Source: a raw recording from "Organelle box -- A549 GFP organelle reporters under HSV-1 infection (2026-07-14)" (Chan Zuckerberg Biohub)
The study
Live A549 human lung adenocarcinoma cells, each well carrying one GFP-tagged organelle marker, are left uninfected or given mCherry-tagged herpes simplex virus 1 (HSV-1) at MOI 3 and imaged on a spinning-disk confocal every 3 h.

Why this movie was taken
It is one field of a systematic collection comparing organelle markers with and without infection (for this marker, 32 infected and 16 control fields), not chosen for what it shows. This well received virus. Top left: GFP-tagged NCLN, an endoplasmic reticulum marker, as a maximum projection that may not span the full cell depth. Top right: label-free phase, one plane. Bottom left: viral mCherry, which reports infected cells, one plane. Bottom right: Hoechst (DNA), one plane. There are six frames, at 0, 3, 6, 9, 12 and 15 h after virus addition; 0.351 µm per pixel. Contrast is fixed, with gamma 0.7; the brightest parts can saturate. Bleaching, drift and focus are uncorrected. Cells can move, divide or detach unseen between frames, and fields of one well may overlap.

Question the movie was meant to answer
Do the ER marker, cell shape, viral mCherry and DNA stain change over 15 h after virus addition, and if so when, how, and in which cells?

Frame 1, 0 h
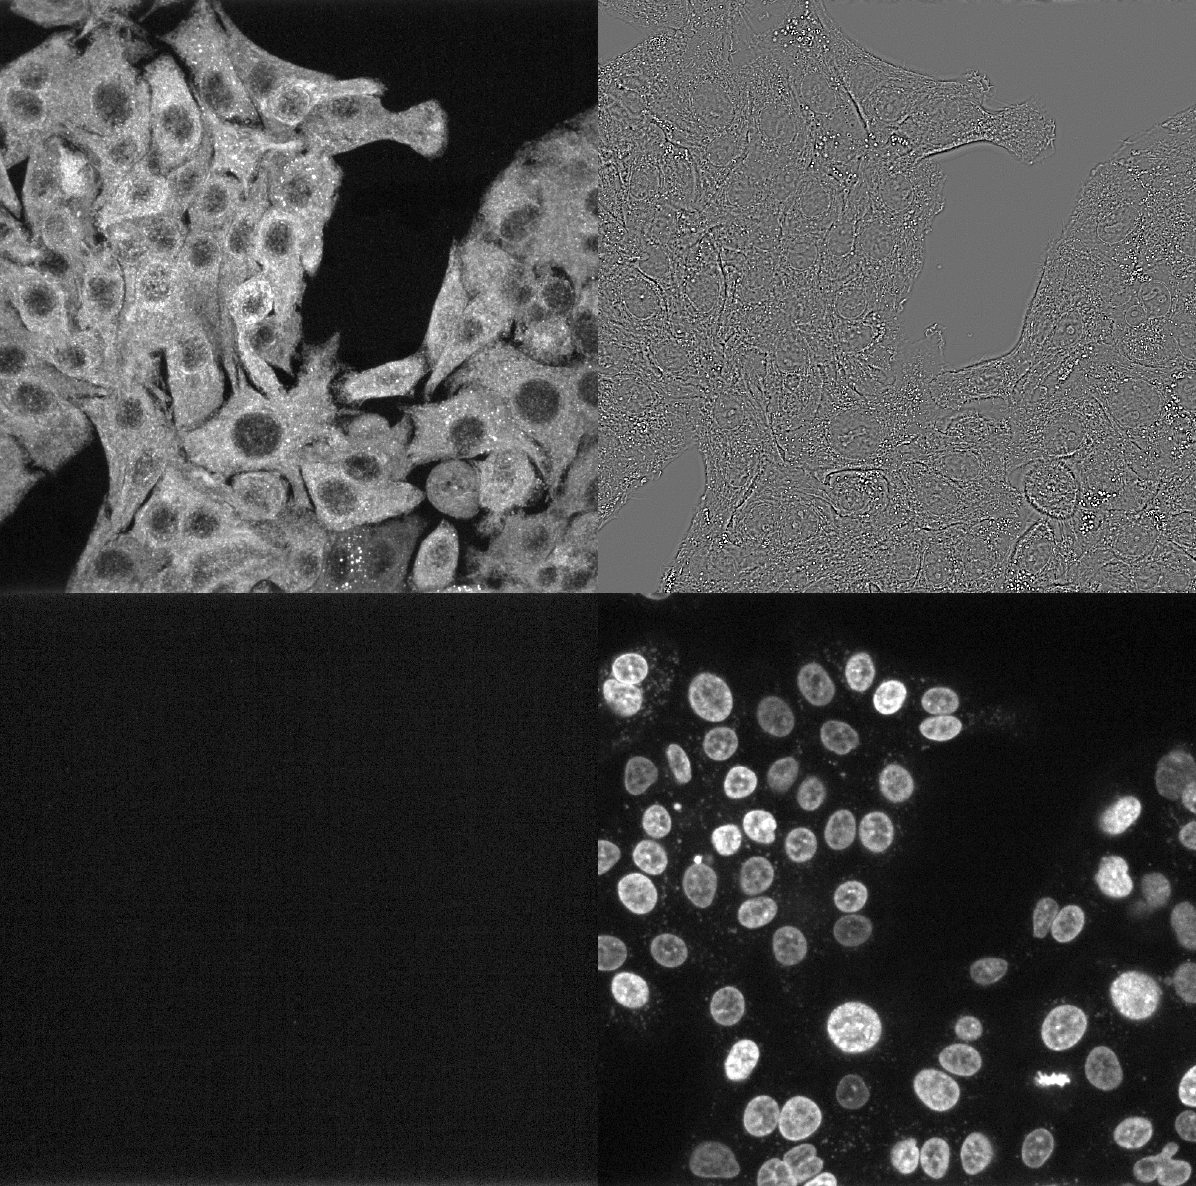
These A549 lung epithelial cells are at the start of an HSV-1 infection, and nothing here yet shows viral gene expression: viral mCherry is at background in every cell. That is expected, because the virus must first bind, fuse, carry its capsid along microtubules to a nuclear pore and release its DNA before reporter protein can accumulate. From other work, NCLN (nicalin) belongs to an ER-membrane complex that works beside the translocon during multipass protein insertion, so it marks the membrane where viral glycoproteins will be made. The nucleus, reported by Hoechst, is where viral DNA will replicate.

The ER looks healthy. NCLN fills the cytoplasm up to the cell edges, surrounds dark nuclei and is denser around some of them. Its level varies between cells, and a few carry bright puncta, including one dim cell low in the sheet; these existed before any infection effect and may be ER whorls, aggregates or lysosomal material.

The cells lie flat in a sheet with open gaps, spreading broad or spiky protrusions along free edges. Most nuclei are oval interphase nuclei with textured chromatin; a few are very large, probably polyploid. One rounded cell holds a metaphase plate, so the population is still cycling. This is the baseline for each later change.

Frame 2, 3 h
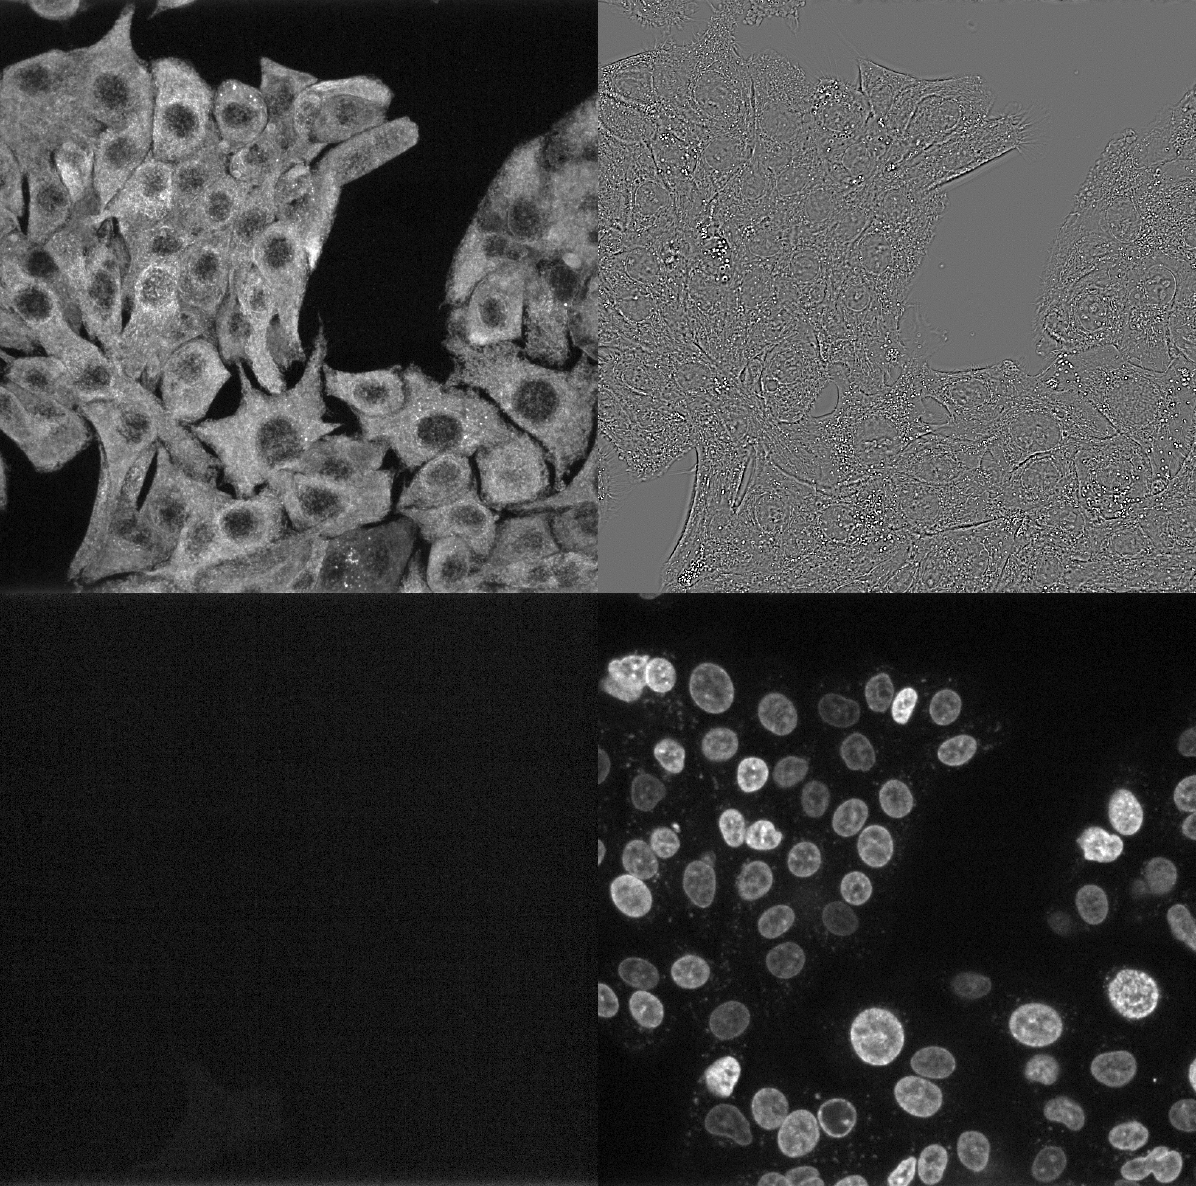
One cell low in the left-hand sheet has probably begun expressing viral genes: mCherry rises just above background across its body, while its neighbours stay dark. That body contains a nucleus with a bright Hoechst rim, a dim interior and one bright internal spot, and beside it an ordinary textured nucleus. In other HSV-1 infections, growing replication compartments push host chromatin against the envelope, in Vero cells from about 4 h [PMC6832731], so this cell is early and probably ahead of the rest.

A dim nucleus with a central spot near here at 0 h is probably the same one, so some of its appearance may predate infection. It then lay in a compact cell with its own NCLN outline, apart from the textured nuclei. The body may therefore be two cells that have fused, although spreading or overlap between frames could also place both nuclei under one mCherry area.

NCLN still surrounds the rimmed nucleus normally, so the ER shows no visible reorganisation yet. Elsewhere cells migrate and remodel their edge protrusions, and the sheet covers slightly less ground than before, whereas uninfected fields spread a little over these hours. The metaphase plate is gone, and two small nuclei nearby are probably its daughters. Many nuclei are dimmer in Hoechst, including in mCherry-negative cells; uninfected fields dim by a similar 25–40%, so this is not an infection effect.

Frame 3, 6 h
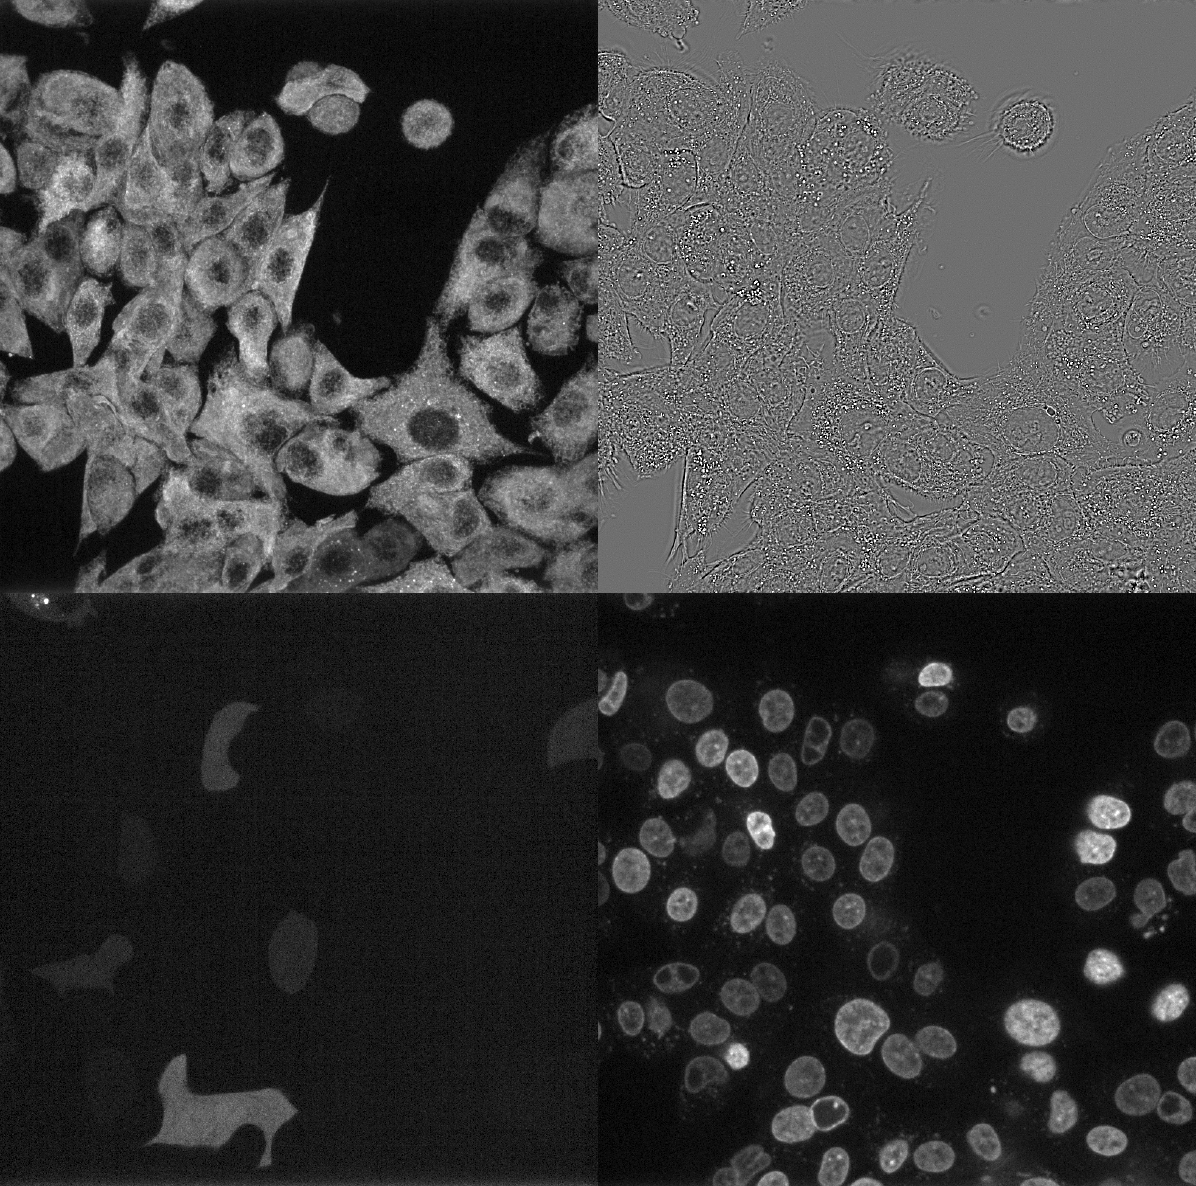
Infection has moved from one cell to many: the cell that led at 3 h is now the strongest mCherry expresser, and at least seven others have risen above background to different degrees. Cells probably started expression at different times or received different genome doses; in other synchronised HSV-1 infections, onset still varies by more than 3 h between cells [PMC5671993]. A cell at the upper-left edge also holds bright mCherry puncta of unclear identity.

Nuclear remodelling accompanies expression. The lead cell still has its rimmed, hollow nucleus with a bright spot, beside a textured one. Most newly positive cells show dim nuclei with Hoechst at the periphery, some split into dark lobes, probably replication compartments displacing host chromatin. About 5 of 7 measurable positive nuclei are rimmed, against 2 of 37 negative ones. Frames 3 h apart cannot show which of the two changes comes first.

NCLN persists without obvious ER collapse, but it covers the nucleus more evenly in the positive cells than in their neighbours, probably because they are thickening and rounding. Contacts have loosened and gaps widened among negative cells too, and the round cell in the open gap is mCherry-negative. Uninfected fields instead spread and close gaps over these hours, so the loosening probably belongs to the virus-treated well, including cells infected but not yet reporting.

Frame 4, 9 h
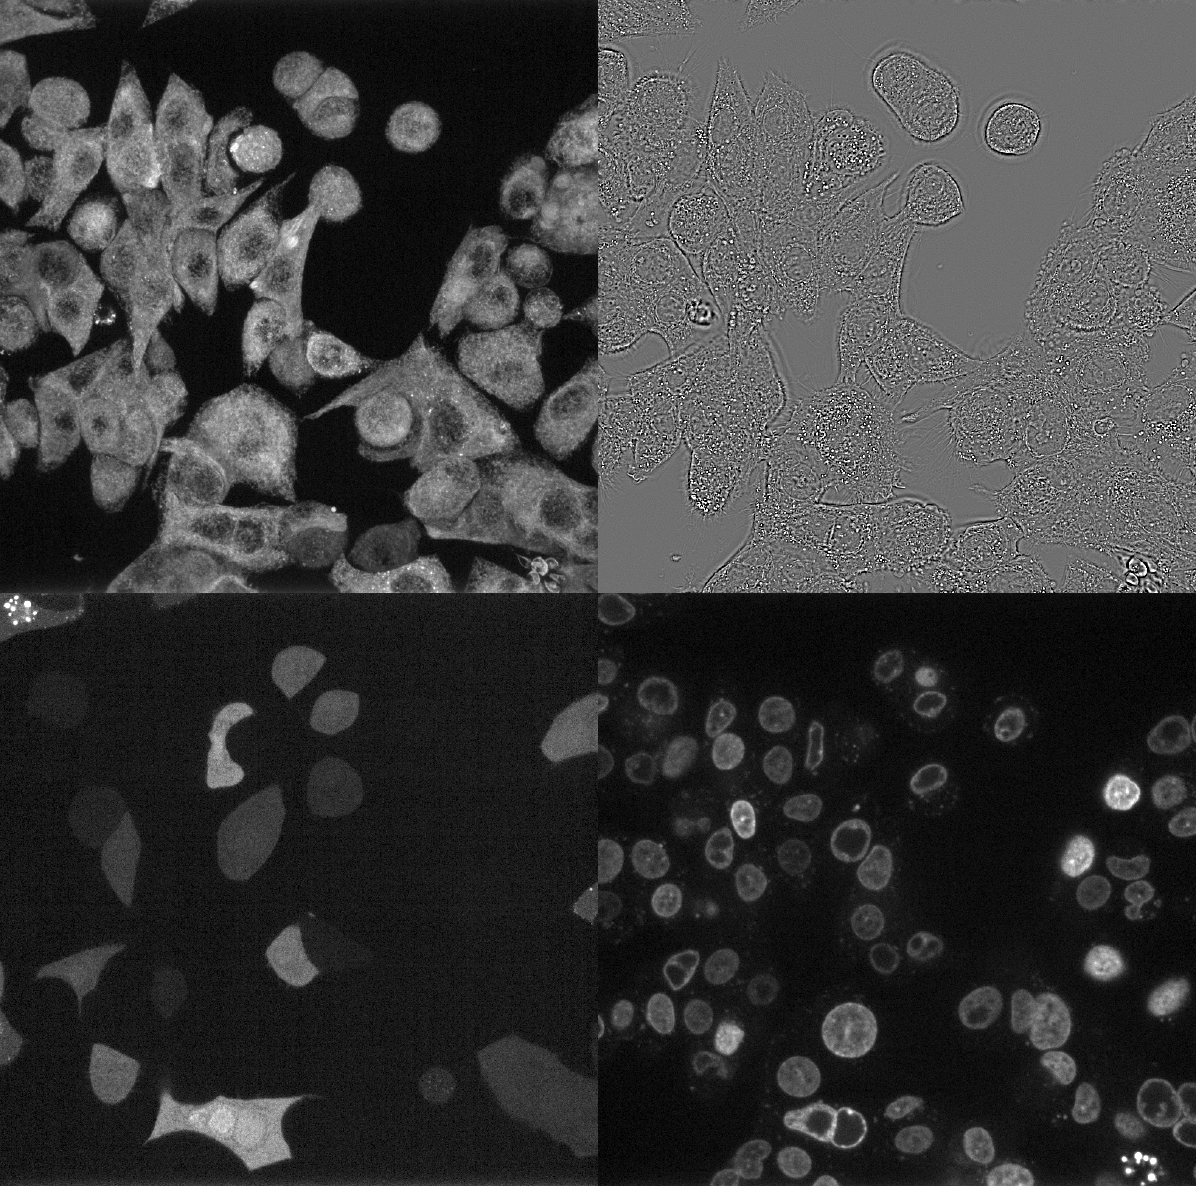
HSV-1 gene expression is now spreading and deepening: roughly twice as many cells carry mCherry as at 6 h, and cells already positive have mostly brightened. The lead cell stays ahead and appears binucleate. At 6 h one nucleus was hollow and the other textured; now both have bright Hoechst rims, and mCherry is also concentrated over the nuclei. Replication compartments therefore probably matured at different rates in nuclei now sharing one cytoplasm. If those nuclei came together by cell fusion, which the 0 and 3 h frames allow, the second may simply have been exposed to infection later.

Rimmed nuclei also appear in several other positive cells, including the pair in the open gap, which has rounded, and a large cell at the lower-right edge. About two-thirds of positive nuclei are rimmed and almost no negative ones, which supports chromatin displacement over a simple loss of stain. Some negative nuclei stay bright and textured.

NCLN still fills infected cells and surrounds the lead cell's nuclei, so the ER outlasts this nuclear remodelling. Across the field it now lies more evenly over nuclei, whether or not mCherry is detectable, and uninfected fields do not show this. New bright NCLN patches occur in apparently mCherry-negative cells, and some negative cells are rounded too. Rounding therefore does not track the reporter, but it goes with virus exposure, since uninfected sheets keep spreading. One cell near the lower-right edge has fragmented DNA, suggesting apoptosis, without clear mCherry.

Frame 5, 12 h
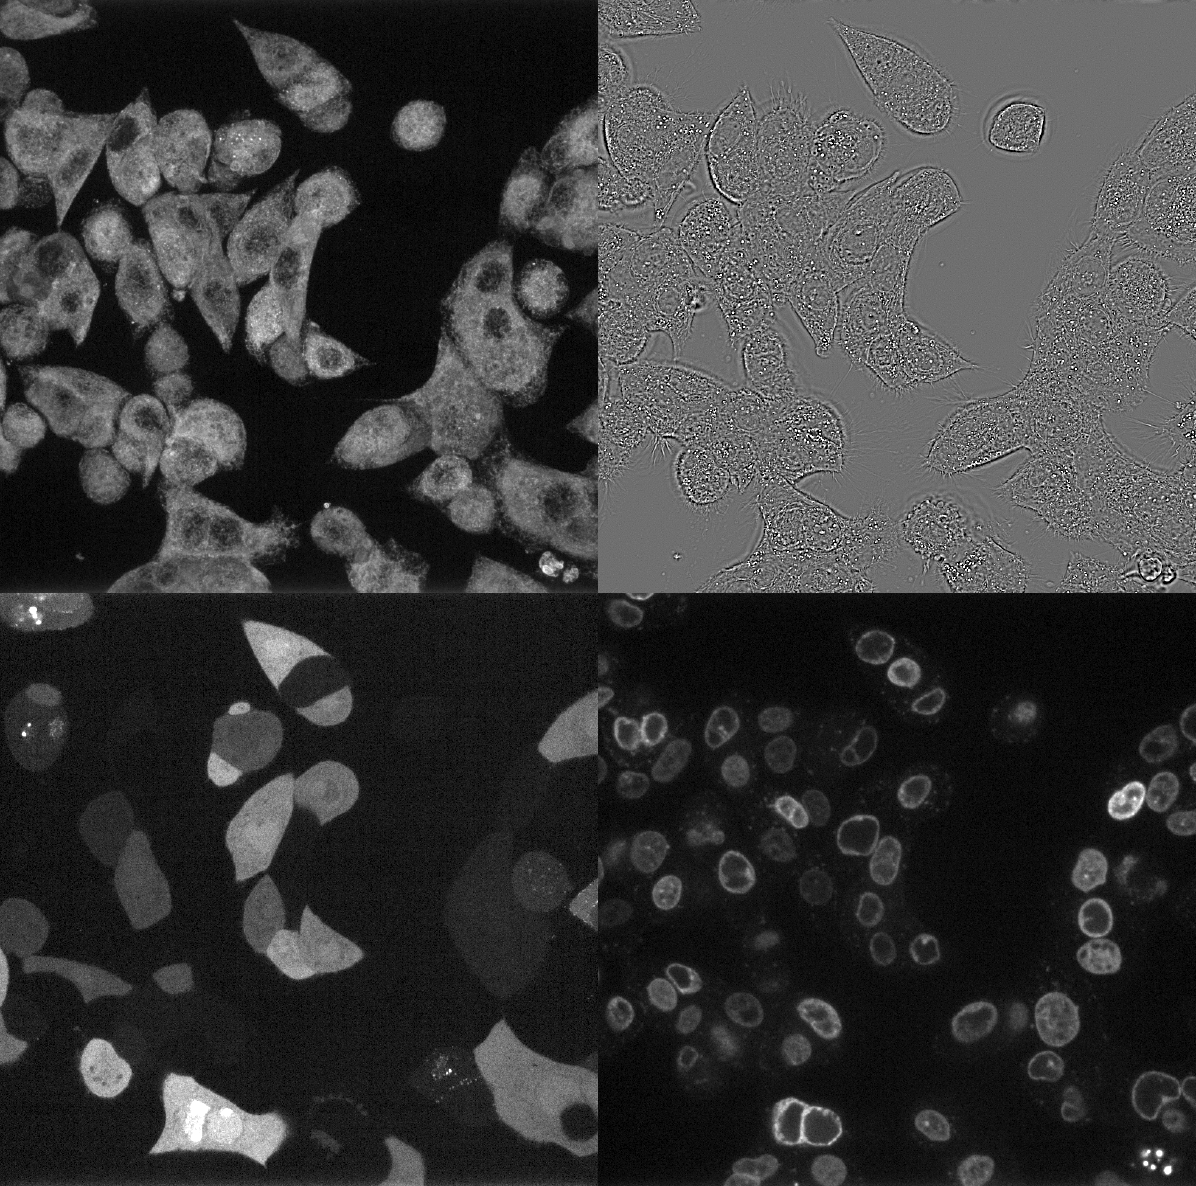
HSV-1 infection is now well advanced in this sheet: most earlier expressers have brightened, and about two-thirds of measurable nuclei lie in cells with mCherry above background, from bright to barely detectable. In the lead cell, mCherry is far stronger over both swollen, rimmed nuclei than in the cytoplasm. The viral reporter product probably accumulates where replication and capsid assembly occur, though the tagged protein is not stated.

In the right-hand sheet, cells have probably fused. At 9 h three adjoining, mCherry-negative cells had separate NCLN outlines. Now one broad body holds three nuclei, its NCLN is continuous, and mCherry is equally faint throughout. One nucleus is hollow and rimmed, the other two still coarsely textured. A single infected cell may therefore have shared its reporter, and perhaps its virus, with two others, so the different nuclear stages need not have arisen in one original cell. HSV-1 glycoproteins can fuse cells, although wild-type virus rarely makes syncytia [PMC5962101]; a membrane marker would be needed to prove it here.

NCLN still surrounds the lead cell's nuclei while its free edge retracts into ragged protrusions, so cell shape is changing before any obvious ER collapse. The bright NCLN patches seen at 9 h have mostly gone, so they were transient.

The rounded group in the gap has respread, showing that rounding is reversible. It contains two strongly positive cells flanking one that is only faintly positive and has a brighter nucleus. The fragmented-DNA cell remains without clear mCherry, probably a bystander death.

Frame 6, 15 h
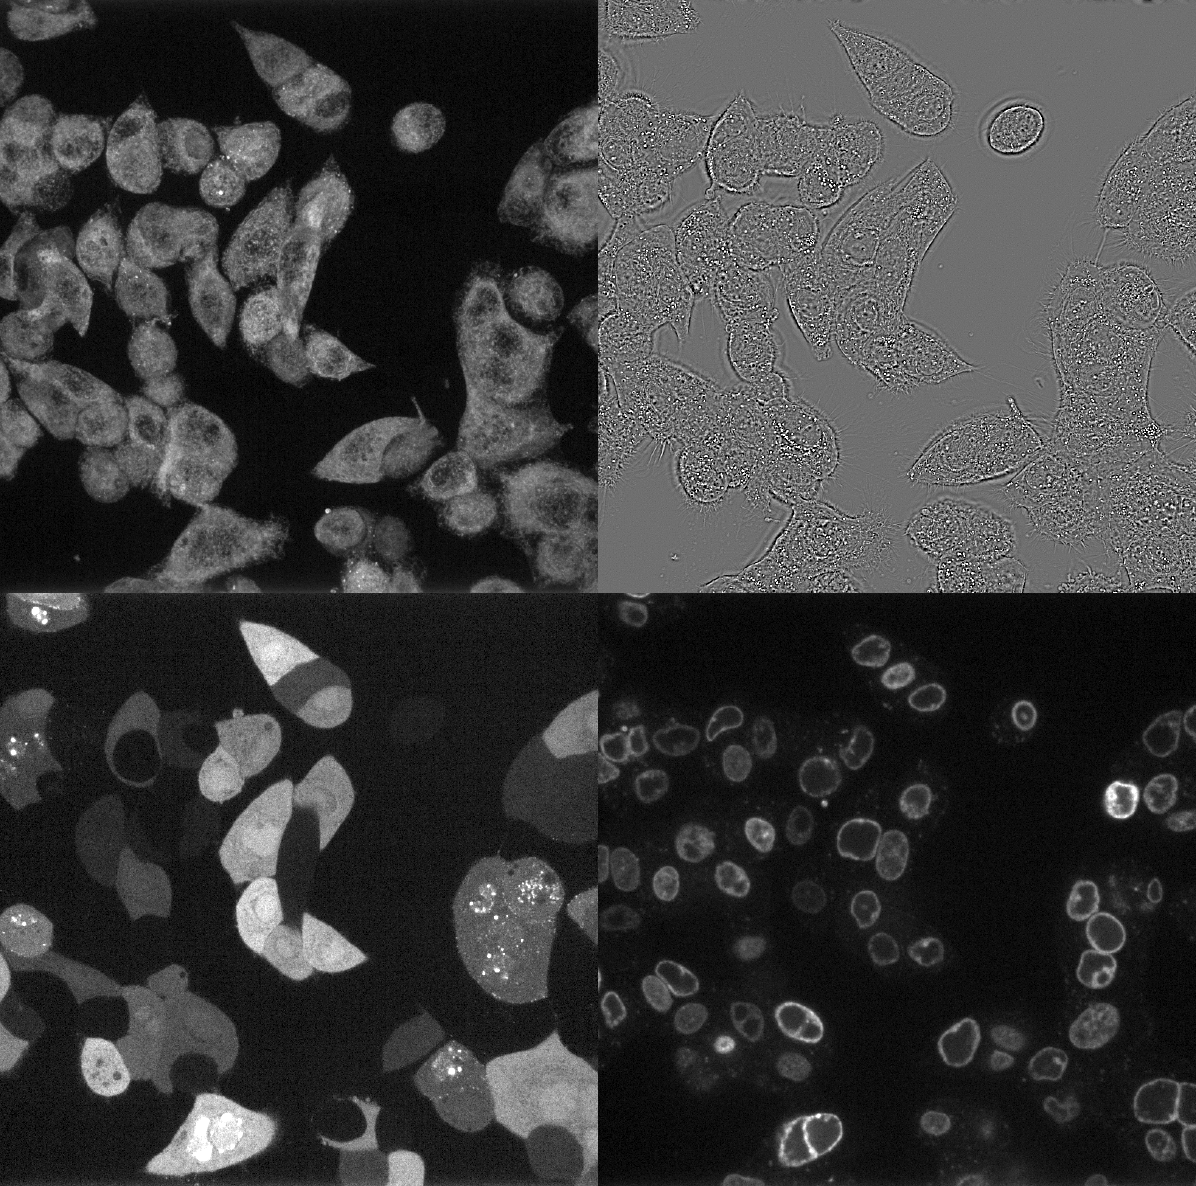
HSV-1 infection is both recruiting cells and maturing inside those already infected. Most cells in the field now carry some mCherry, and the middle cell of the gap group, faint at 12 h, has brightened severalfold. About two-thirds of positive nuclei are rimmed. Several bright cells now concentrate mCherry over their nuclei, as the lead cell did from 9 h.

In the right-hand sheet, the large body with three nuclei has brightened. All three nuclei are now rimmed or lobed, so nuclei that differed at 12 h have converged, as expected if they share one infected cytoplasm. It has also gained mCherry puncta, some over those nuclei, which could be viral assembly sites or aggregates. The rounded neighbour with puncta was brighter than this body at 12 h and now matches it almost seamlessly in mCherry, although NCLN still marks a boundary. It may be joining the same body, but overlap is not excluded.

In the lower left-hand sheet, a large cell becomes clearly positive; its nucleus was already rimmed at 12 h, when its mCherry was barely above background. Reporter brightness is therefore a poor guide to nuclear stage.

The lead cell has contracted into a tapered body, and NCLN now covers its nuclei more evenly, probably through thickening. NCLN persists in strong expressers, so ER collapse is still not evident at 15 h. The cell with fragmented DNA is no longer seen and has probably detached or broken up.

